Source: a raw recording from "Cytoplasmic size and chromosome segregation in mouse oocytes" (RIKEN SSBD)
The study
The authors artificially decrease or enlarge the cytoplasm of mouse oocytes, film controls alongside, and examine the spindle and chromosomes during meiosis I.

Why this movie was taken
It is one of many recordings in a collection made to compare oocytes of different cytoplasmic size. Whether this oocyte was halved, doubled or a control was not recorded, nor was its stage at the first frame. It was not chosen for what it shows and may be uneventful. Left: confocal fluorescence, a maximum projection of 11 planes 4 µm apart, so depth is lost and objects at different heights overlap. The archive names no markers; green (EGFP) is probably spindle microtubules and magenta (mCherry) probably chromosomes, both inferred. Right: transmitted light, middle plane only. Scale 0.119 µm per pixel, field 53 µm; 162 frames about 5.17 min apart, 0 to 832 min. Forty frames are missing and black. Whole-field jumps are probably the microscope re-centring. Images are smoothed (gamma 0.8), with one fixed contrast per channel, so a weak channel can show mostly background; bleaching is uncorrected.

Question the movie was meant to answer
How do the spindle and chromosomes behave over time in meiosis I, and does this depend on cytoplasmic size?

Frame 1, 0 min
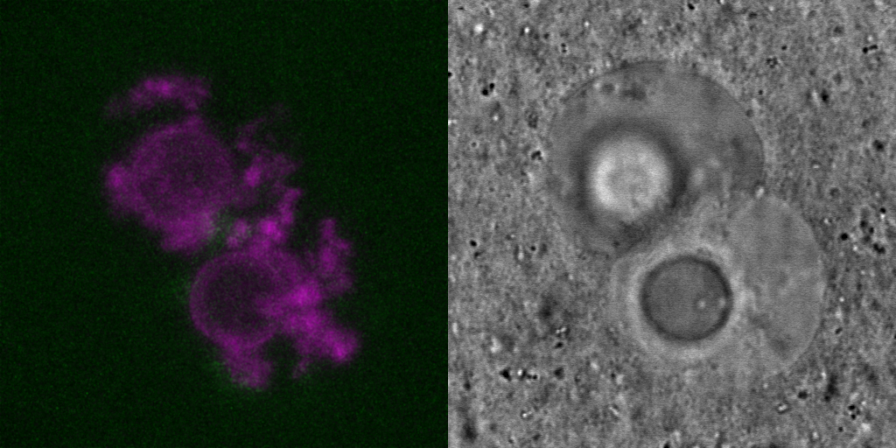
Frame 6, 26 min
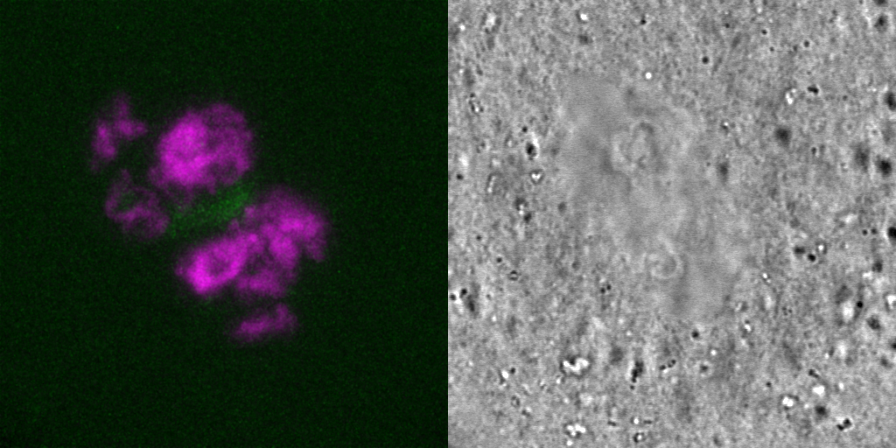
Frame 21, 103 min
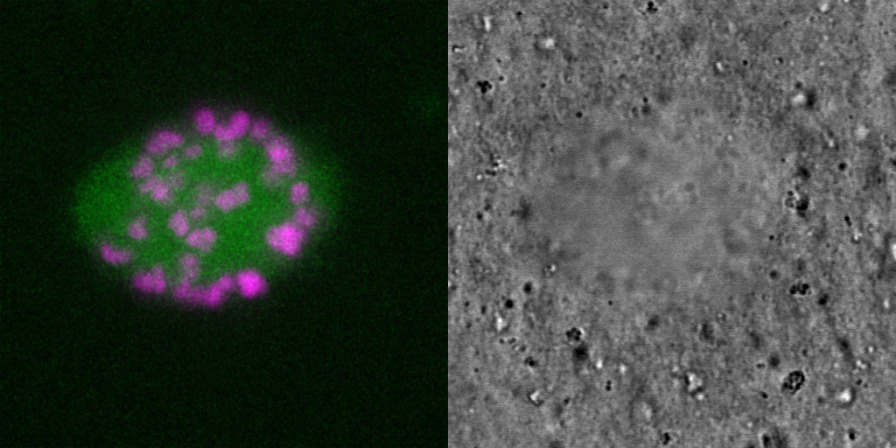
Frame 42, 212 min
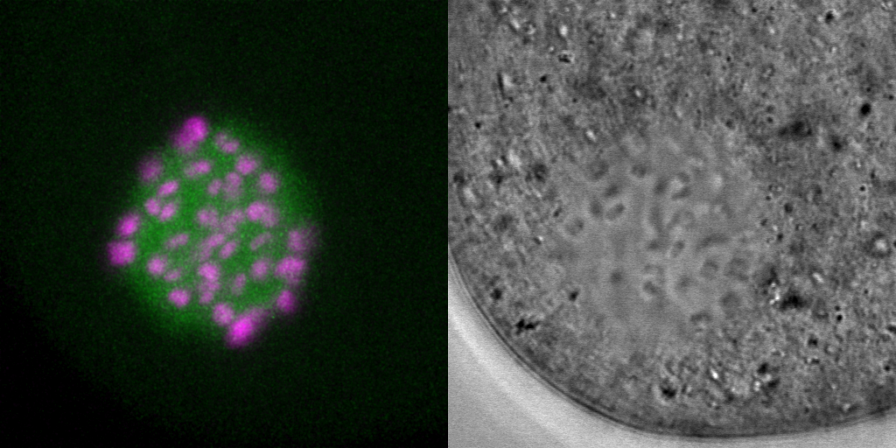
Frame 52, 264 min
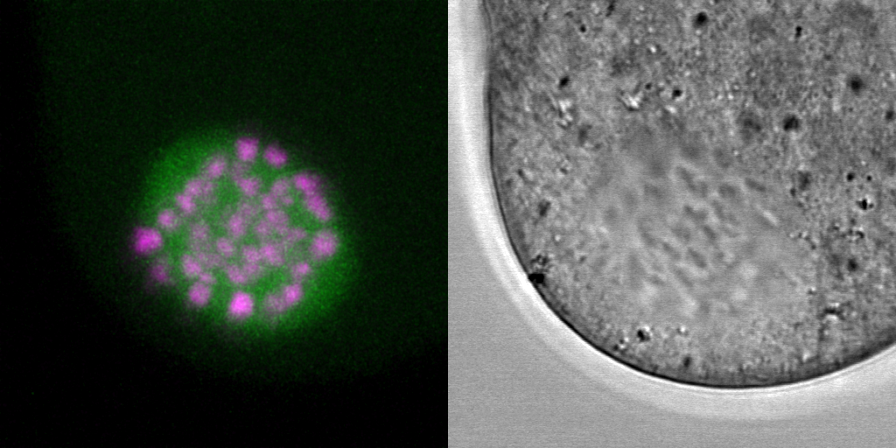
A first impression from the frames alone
Two germinal vesicles break down together and pool their chromosomes on one bipolar spindle. Seen: two touching nuclei lose their borders within the same 5 to 10 min. Weak microtubule signal then appears in the space between the two chromosome groups (26 min), and all chromosomes later ride one ellipsoid that becomes a single bipolar spindle. Roughly 35 to 40 bodies suggest a doubled set. Known: acentriolar mouse spindles self-organise from many organizing centres and chromatin signals. Inference: the overlap of two chromatin signals between the nuclei may be where the common array starts, so closeness of the nuclei may decide between one spindle and two. The background does not say this oocyte was fused.

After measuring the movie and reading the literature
Two touching egg nuclei build one shared spindle
In both of the two mouse oocytes seen to start with two touching nuclei, the nuclei broke down and their chromosomes ended on one spindle; in one of them a probable microtubule focus already lay between the nuclei beforehand, but in the other it did not clearly do so.

Three tests that the mechanism needs cannot be run here: a label for organizing centres, original z-stacks, and fused oocytes with nuclei held apart. One that could be run, repetition in the other two-nucleus movie, did not support a seed between the nuclei.

A mouse oocyte normally has one germinal vesicle and 20 bivalents. This one has two nuclei in contact; both blur at 20.7 min and are gone at 26 min. Later 33-37 bodies are detected, against 16-19 with the same detector in two single-nucleus movies. The detector undercounts, so a doubled set of 40 fits. That the oocyte was fused is inferred; the record does not say so.

The two chromosome groups stay apart until 52 min while their distance falls from 17.9 to 9.2 um, and have merged by 67 min. One green body and one anaphase figure follow. The second two-nucleus movie, L32, also makes one spindle, with 33-36 bodies. So one shared spindle is seen in 2 of 2 such oocytes.

The first reader's timing needs correcting. Green is in the cleft at 0 and 15.5 min, with both nuclei intact, not first at 26 min. At 0 min the central patch holds 58% of the perinuclear patches and others lie elsewhere; at 26-31 min a central patch holds 92-96%. This suits known biology: mouse organizing centres gather on the nuclear membrane before breakdown. It weakens, but does not exclude, the idea that overlapping chromatin signals begin the array.

Several measurements go against a simple seed. The patch nearly disappears at 20.7 min. At 41 min, wider strips show green peaks over both chromosome groups as well as between them, so my earlier single-peak profile depended on strip width. In L32 only 3 of 13 pre-breakdown frames have even a tiny patch near the midpoint, and none dominates. The seed is therefore clear in 1 of 2 oocytes, and its causal role is untested. Because the data are maximum projections, a focus above or below the contact could appear to lie in it.

The nearest paper opened concerns zygotes, where two adjacent genomes build two arrays that align and appear fused. A comparable brief stage is not excluded here. Whether nuclear distance decides one spindle or two cannot be tested, since both oocytes start with touching nuclei. The source paper could not be opened, and oocyte fusion is an old technique, so the shared spindle is probably not new. Left over is a modest lead: follow labelled organizing centres through breakdown with nuclei touching or apart.

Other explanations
1. Chromatin (Ran) signals start the array (the first reader's overlap idea). For: the large growth follows breakdown; L32 makes one spindle without a clear earlier focus; Ran activates MTOCs around chromosomes. Against: cleft patches at 0 and 15.5 min with nuclei intact. About 30%. The overlap itself was not tested.

2. Arrays form around each group and fuse with the central one, as in zygotes. For: three peaks at 41 min with wider strips. Against: at 26-31 min, before these, 92-96% of green is one central patch. About 25%; frames 8 and 10 are black, so a brief dual stage is not excluded.

3. Two spindles stacked in depth. Against: one anaphase figure with two chromosome masses. Under 3%.

4. One lobed nucleus with two nucleoli. Against: two rims and 33-37 bodies; L30, one nucleus with two nucleoli, gives 17-19. Under 3%.

5. Projection, bleed-through or display. Bleed-through does not fit: green is high where magenta is low at frames 4-11. A maximum projection could place an out-of-plane perinuclear focus over the cleft; not excluded.

6. Nuclear distance decides one spindle or two: cannot be tested, as both oocytes begin with touching nuclei.

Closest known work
Nearest opened: PMC8563290 (passages read). Bovine zygotes, and mouse zygotes by citation: each genome first builds its own array; close ones align and appear fused at metaphase, and those about 30-65 um apart stay separate. Same: two nuclei in one cytoplasm, apparently one spindle when close. Different: mitosis with pronuclei. Left as new: meiosis I with two GVs, and in one oocyte a central green patch before breakdown.

PMC11749342 (passages read): mouse aMTOCs gather at the nuclear membrane and cluster centrally after breakdown; one nucleus.

PMC7253481 (passages read): a GV oocyte fused to an MII oocyte forms a bipolar spindle around MI chromosomes; not two GVs.

PMC12800424 (passages read): double-sized embryos; cites Gulyas 1984 on mouse oocyte fusion, which was not read and may already report shared spindles.

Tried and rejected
Single midpoint peak as proof against dual arrays: rejected, because it depends on strip width at frame 9. Seeding as a general rule: rejected, because L32 does not show it. Cell radius from cytoplasm arcs: 28.8-39.5 um against 26-28 um in the singles, but arcs are partial and deformed, so size was not assigned. Transmitted low-texture area: unreliable in L32. Two-cluster distance alone: it also splits single nuclei. Ten searches found no open paper on two-GV mouse oocytes sharing a spindle, but most returns were unrelated, so this is weak evidence of absence. Not possible here: z-stacks, pericentrin label, nuclei held apart.

